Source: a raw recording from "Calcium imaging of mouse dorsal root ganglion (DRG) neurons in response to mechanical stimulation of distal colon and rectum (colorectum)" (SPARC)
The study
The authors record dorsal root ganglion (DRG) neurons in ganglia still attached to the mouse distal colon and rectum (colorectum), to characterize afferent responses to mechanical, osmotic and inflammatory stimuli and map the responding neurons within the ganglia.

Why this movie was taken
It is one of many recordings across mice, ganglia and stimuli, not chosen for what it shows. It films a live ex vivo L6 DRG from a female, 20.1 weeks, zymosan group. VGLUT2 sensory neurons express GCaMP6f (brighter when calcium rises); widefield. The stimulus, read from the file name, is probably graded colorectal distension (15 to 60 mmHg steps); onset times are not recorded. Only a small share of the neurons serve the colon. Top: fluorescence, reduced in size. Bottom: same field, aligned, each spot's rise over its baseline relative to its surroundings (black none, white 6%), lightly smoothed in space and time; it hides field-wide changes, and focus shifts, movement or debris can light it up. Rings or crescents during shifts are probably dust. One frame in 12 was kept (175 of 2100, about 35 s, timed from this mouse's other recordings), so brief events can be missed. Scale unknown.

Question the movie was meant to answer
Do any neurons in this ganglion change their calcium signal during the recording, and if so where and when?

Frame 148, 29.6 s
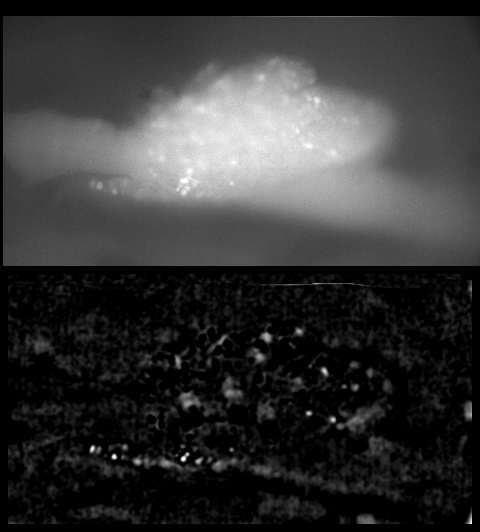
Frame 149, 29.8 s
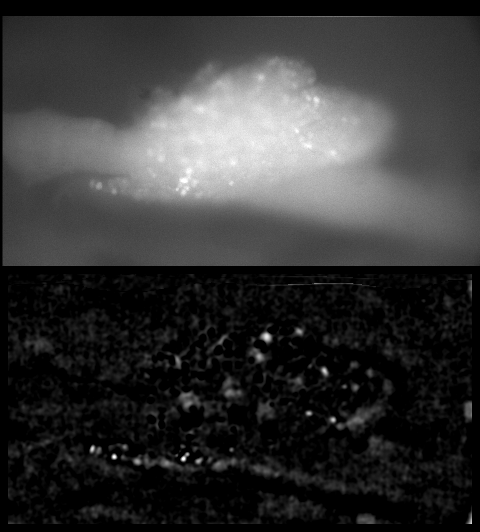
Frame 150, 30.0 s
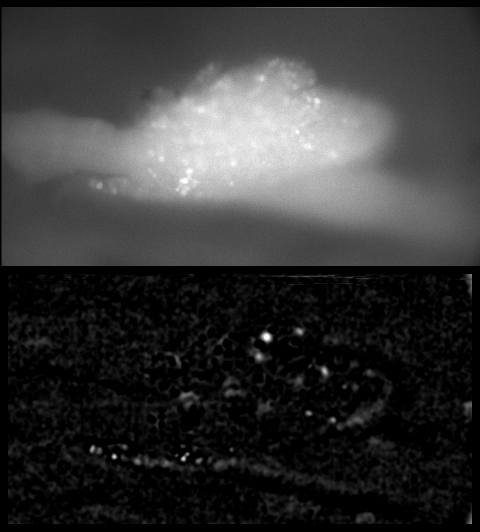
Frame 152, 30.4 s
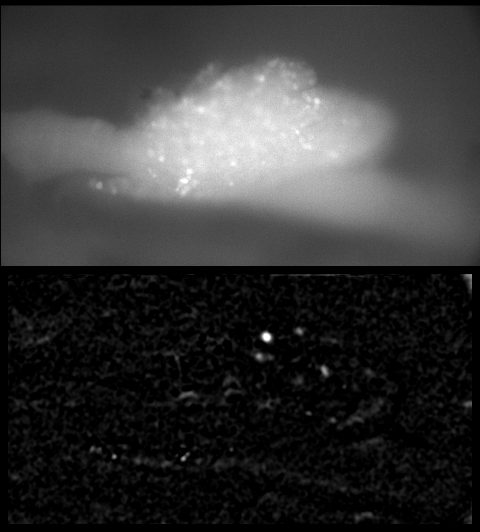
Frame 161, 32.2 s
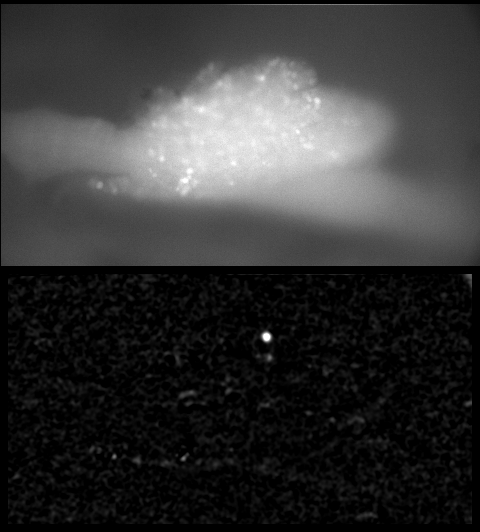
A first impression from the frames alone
A silent neuron is recruited late in the largest displacement and holds a high calcium plateau for seconds after the tissue moves back. Seen: there is no convincing signal at this soma in the first three displacements. A diffuse trace appears about 3.5 s into the fourth hold and becomes a compact spot by 29.6 s. It exceeds the map ceiling by 30.2-30.4 s, stays near 11% until about 33.4 s, and is still about 9% at 35.0 s. The other three somata clear over the same period. Known: GCaMP6f transients in DRG somata usually recover within 1-2 s, as cited in the notes (PMC6513768). Inference: the cell fires a long after-discharge, answers a slow mediator released in the stretched wall, or clears a large calcium load slowly, perhaps through mitochondria. The flat top followed by a late fall suits maintained entry or mitochondrial release better than simple exponential clearance. In zymosan-treated tissue an outlasting discharge could be a sign of sensitization.

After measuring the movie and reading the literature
A late, slow calcium rise in one neuron
One sensory neuron in a mouse ganglion stayed quiet through three stretches of the attached gut, lit up late in the fourth and stayed lit for at least 5 seconds after release; the same cell also lit up late when fluid was run through the gut, so it is not reserved for the strongest stretch, and why it is late and slow is not known.

Untested, first: there is no second distension at this plane, no stimulus-free run, no spike record and no untreated mouse. The account below rests on one soma and two events.

The neuron is real and behaves largely as the first reader described. Its fluorescence is flat through three steps of gut distension, climbs from about 28.5 s, some 3.5 s into the largest displacement, peaks at 11.5% at 32.6 s and is still 8.6% when the file ends, while three other responding somata fade within about 2-3 s of release. The spot moves with the tissue at release and is soma-sized; the diffuse start is the cell out of focus. Published step order and timing suit 15, 30, 45 and 60 mmHg, so this is probably the 60 mmHg step (inference). Frame skipping and resizing cannot make a signal of this length.

The reading changes with the sister recording. In the fluid-shear movie, the only other one opened at this plane, the same soma rises to 14.6%. It begins about 7 s after the prompt afferents and declines to 10% of peak by 26.6 s while tissue pulses go on. So the cell is not silent and not reserved for the largest stretch, and its slow event does not need a release. The two events agree to within noise over rise, peak and early decline (RMS 0.64%, against 0.92-1.76% for four other cells). That is weaker than it looks: the others also correlate at 0.952-0.986, soma C fits nearly as well if its time axis is stretched, and the distension tail was not recorded. Soma C also declines slowly under steady shear, so the shear decline may be adapting firing.

My best account is a slow, self-limited response whose duration is set by the cell, by a fixed burst or slow calcium clearance (about even odds). Continued firing after release remains possible; that zymosan caused it is untested. Why the onset is late is open: a threshold reached late, a slow signal or contraction in the gut wall, or spontaneous timing. A different spot in Lyr2 turned on only at release and is late under Lyr1 shear, but its position was flat in this distension run.

Nearest is PMC6513768, with the same preparation, whose 1-2 s recovery concerns single spikes. Cell-consistent transients and plateaus after long trains are known in other DRG neurons. What is left as new is the seconds-long delay to both stimuli in one neuron. Repeats at this plane, with an unstimulated run and full-rate frames, would settle whether it is evoked.

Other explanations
1. Spontaneous slow transients (0.25-0.3). FOR: delays of 3.5 and about 7 s, unlike A, B and C; the refuter named by the first reader ('plateaus without distension') is partly met, since it fires under shear. AGAINST: none in the quiet first 5 s of either movie; under shear the rise starts about 1 s after the third of three large tissue pulses. Only two events in 70 s; no unstimulated run.
2. After-discharge, that is firing that continues after release (0.25); caused by zymosan sensitization (0.1 at most). FOR: outlasts release by at least 5 s while three neighbours fade. AGAINST: a similar time course, larger, during shear. Not excluded, because spikes were not recorded; zymosan cause untested.
3. Slow mediator or delayed contraction in the gut wall (0.3, concerns the onset and can coexist with the best explanation). FOR: late under both stimuli; in Lyr2 distension another compact spot (main-frame x 207, y 152) rises from 0 to 2.8% only at release of the fourth step, and a spot at that position rises at 8.2 s under Lyr1 shear. AGAINST: that same position is flat in the main movie, so it did not repeat across the two distension runs, though the plane differs.
4. Ordinary high-threshold afferent with slow summation (overlaps with the best explanation). AGAINST as a class label: it also responds during shear, unless that event is spontaneous.
5. Focus, motion, dust, debris (under 0.02): moves with the tissue, soma-sized, recurs at the same soma.

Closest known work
NEAREST: PMC6513768 (opened, passages): same preparation, indicator, stepped distension and shear. States that GCaMP6f usually returns to baseline in 1-2 s, that signals summate above 0.5 Hz, and that calcium handling differs between neurons. The 1-2 s refers to single-spike transients, so it does not make a longer response after a spike train abnormal. Left as new: in one neuron, a response several seconds late to both stimuli that is still near its peak 4-5 s after release.
PMC6709205 (opened, passages): parvalbumin DRG neurons, GCaMP6s; transients of consistent shape, plateau in the decay after more than 50 action potentials. Differs: slower indicator, other cell type, electrical stimulation.
PMC7991386 (opened): source method, above.
PMC4220011 (opened, passages): sustained colonic afferent responses to noxious distension depend on NaV1.9; nerve recording, no somatic calcium.
PMC3791392 and PMC5117853 (opened for words only, no hits).

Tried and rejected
My own first specificity test was unfair and is withdrawn: it set r = 0.988 for this soma over a short window against 0.48-0.72 for other cells over whole traces. In the same window the others reach 0.952-0.986; only the residual separates them, and not if time-stretching is allowed.
Focus and motion: rejected.
Plateau as clipping: the map does clip at white, but the unclipped fluorescence shows the same shape.
Processing: the top panel is reduced in size and one frame in 12 is kept, so spikes and brief events are lost; this cannot create a rise and plateau lasting over 6 s. The map's smoothing was avoided by measuring the fluorescence. Surround subtraction was checked: the disc rises from 132 to 150 counts, the ring stays at 131-136.
Lyr2 and Lyr3 as tests of this soma: not possible, out of plane; Lyr3 distension shows up to 2% there, following drift.
Second late spot (x 269, y 91): weak, absent under shear, left as possible.
Late rise in Lyr2 near a bright soma (main x 268, y 81, 3-4%): uneven outline, undecided.
A check stopped with an error in its last part; rerun as a check.

